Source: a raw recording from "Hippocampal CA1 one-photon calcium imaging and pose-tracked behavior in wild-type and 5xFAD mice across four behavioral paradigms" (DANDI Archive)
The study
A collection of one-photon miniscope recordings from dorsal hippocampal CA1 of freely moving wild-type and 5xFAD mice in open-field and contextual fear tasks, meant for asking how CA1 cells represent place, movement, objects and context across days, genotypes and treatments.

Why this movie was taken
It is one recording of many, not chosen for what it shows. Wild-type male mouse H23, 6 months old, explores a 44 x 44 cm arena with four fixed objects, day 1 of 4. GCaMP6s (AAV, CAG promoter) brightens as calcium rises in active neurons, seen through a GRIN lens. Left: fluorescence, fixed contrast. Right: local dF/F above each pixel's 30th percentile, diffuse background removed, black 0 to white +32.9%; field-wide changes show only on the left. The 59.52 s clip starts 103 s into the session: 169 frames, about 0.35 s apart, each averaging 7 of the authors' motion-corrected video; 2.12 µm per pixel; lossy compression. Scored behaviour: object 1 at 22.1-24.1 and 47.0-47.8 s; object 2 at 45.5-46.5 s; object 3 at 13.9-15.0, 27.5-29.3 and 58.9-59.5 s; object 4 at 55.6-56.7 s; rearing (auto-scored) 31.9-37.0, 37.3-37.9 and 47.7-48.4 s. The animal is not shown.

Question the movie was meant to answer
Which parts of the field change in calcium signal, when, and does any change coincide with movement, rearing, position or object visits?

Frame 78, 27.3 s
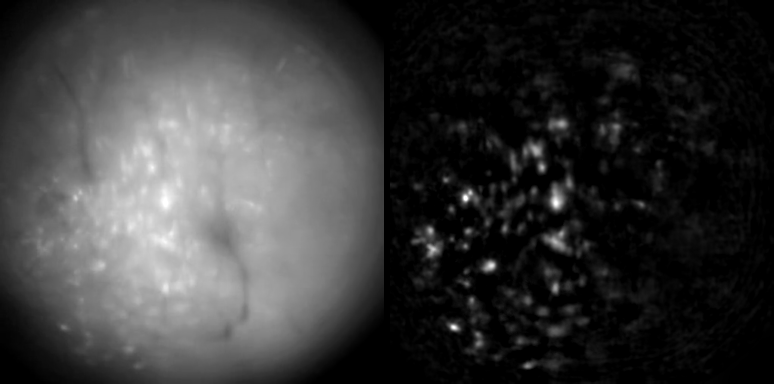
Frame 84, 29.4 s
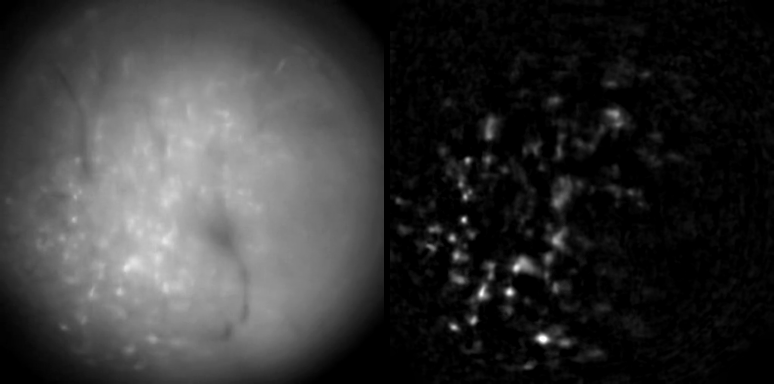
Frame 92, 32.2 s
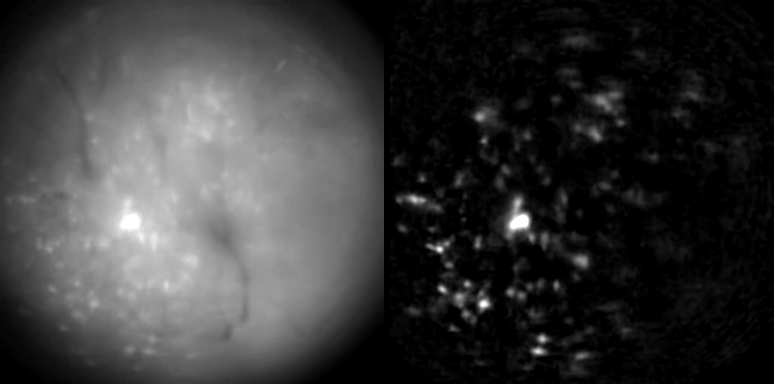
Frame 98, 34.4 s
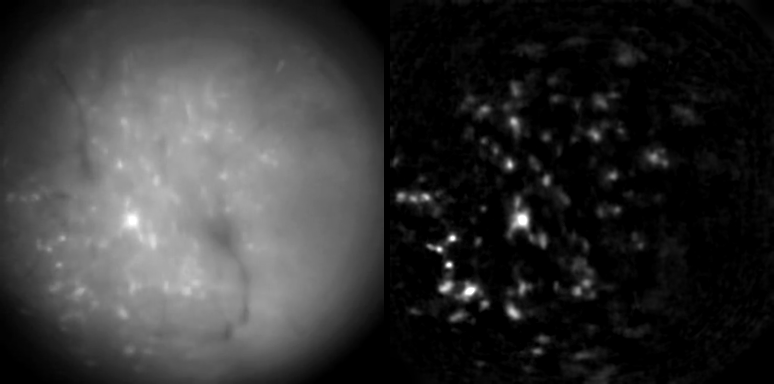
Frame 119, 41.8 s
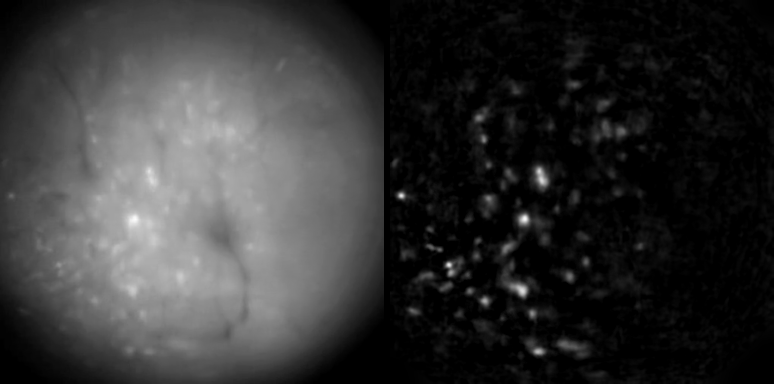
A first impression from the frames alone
A CA1 cell re-fires almost exactly through the one long, nearly stationary spell and stops as running resumes. Seen: the source is absent before about 30 s, appears at 30.1-30.5 s, surges at 31.9 s, stays at one fixed core while dimming and recovering several times, and fades from about 43 s. Scored speed is 2-5 cm/s from 32 to 42 s and climbs to about 11 cm/s afterwards, so the firing window matches low speed better than the rears, which end at 37.9 s. Inference: it could be an immobility-preferring cell, or a place cell whose field the mouse happened to sit in. A dendritic-plateau event followed by place firing is also possible. With one stationary spell, staying still and staying in one place cannot be separated.

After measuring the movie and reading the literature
One hippocampal cell stays active while mouse lingers
One source of light, probably a single brain cell, rose repeatedly for about 15 seconds as a mouse arrived at, lingered in and left one part of its arena; an ordinary place-coding cell kept active because the mouse stayed put would explain it, but that could not be tested here.

What cannot be shown comes first. Whether this source codes place, stillness or something else is untested: there is no position track and no second visit, and the clip is one minute of a ten-minute session. The one population test of the preferred account that allows for slow drift did not reach significance in this movie (p = 0.16).

What is seen is one source in one spell. It stays at one position while vessels do not move, is silent for 26 s, then rises several times over about 15 s. With a median half-decay of 2 s among sources, this implies continued firing.

The first description needs two corrections. The surge at 31.9 s mixes this source with a neighbour about 22 µm away and a diffuse glow as a rear begins, and the display clips; the source itself peaks at 35-40 s. And firing does not match the slow spell almost exactly: its firm onset is near 30 s, at mean speeds of 7-9 cm/s, and the glow is gone by about 46.5 s.

Could processing create it? Averaging seven frames smooths timing to 0.35 s, and lossy compression and clipping distort amplitude at 32-34 s. The percentile baseline affects the right panel, but the source is plain in the left panel. Processing does not explain it; excerpting can make it look tied to one spell.

Low speed is a weak explanation but not excluded. The correlation is -0.61, sixth lowest of 259, yet 31 sources favour low and 36 high speed. The source is at most 7% of peak in earlier 4-6 cm/s bins, as are most such sources (12 of 13 under 20%). On day 2 the spot is quiet through a long stop, although 24 of 40 nearby spots are active that day; the cell itself could not be identified.

A spatially tuned cell prolonged by dwell is my best guess, about 50%. Activity fits one unbroken centre-zone stay, 25.9-44.8 s, and the ensemble stays most alike at 34-37 s. Against it, 14.9 s of earlier centre-zone time left the source silent, so any field is smaller than that zone. Longer events at low speed have the same sign in five of five movies but are significant in two.

Persistent place-linked firing in still mice is already reported, head-fixed (PMC13400744) and freely moving (PMC11888600). Nothing here is established as new. The record does not report this cell, and the source paper was not found. The decisive check is the deposited whole-session trace against position and speed.

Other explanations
1. Immobility-preferring cell, about 15%. For: r = -0.61, strongest at 34-40 s, decline as speed returns to 11 cm/s. Against: firm onset at 7-9 cm/s; no strong activity at that spot through a long day-2 stop (1 of 1; identity and drift uncertain).
2. Plateau-triggered new place field, about 13%. For: silent before, first strong event seen. Against: the abrupt flash belongs largely to a neighbour, onset is graded. No later visit, so untested; compatible with the place account.
3. Object-3 after-response, rearing or head-scanning, about 15%. For: weak rise during the object-3 visit; surge at rear onset 31.9 s. Against: no response at object 3 at 13.9-15.0 s or at the rear at 47.7 s (1 prior visit, 1 other rear); activity outlasts the rear (37.9 s) by over 4 s.
4. Mixed sources, scattered light, drift or display artefact as a whole account, about 7%. True of the 31.9 s surge; isolated core at 30-31 and 36-43 s and stable vessels argue against it for the rest.

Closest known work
Nearest: PMC13400744 (opened). Head-fixed mice; CA1 place cells keep firing in-field during awake immobility (3.82 against 12.90 Hz running), about half rising with arousal. Same: location-linked firing while still. Differs: electrical recording, treadmill, known fields; here one calcium source, free movement, field unknown.
PMC11888600 (opened). ThermoMaze, freely moving mice; place-specific CA1 firing persists in waking immobility, measured in sharp-wave ripples. Differs: needs electrodes, many cells.
PMC12483510 (opened). Place-field formation with varied calcium dynamics, head-fixed; times below 5 cm/s excluded. Bears on the plateau rival.
PMC8775446 (abstract only). Calcium imaging of place-cell formation in freely exploring mice.
Left as new: nothing established; only one untested example.

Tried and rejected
Local NMF (a check failed on a parameter name) gave the core a false zero at 32.2-33 s by merging core and neighbour; Gaussian fits replaced it, but clipping still spoils 32-34 s. Day-2 footprint match: 0.53 at a fixed position and 0.80 with a 2 px search, but random pairs reach 0.92 at the 95th percentile, so neither identifies the cell. The phase-correlation patch near the cell failed; a constrained search succeeded on the background image (r 0.76) but was weak on the activity maps (r 0.23). Single-cell r = -0.61 not taken as speed tuning, since low- and high-speed sources are equally common (31 and 36 of 259). Dwell effect on event length: fails circular shift in 3 of 5 movies. rec_16240090, a motionless mouse, was not opened.

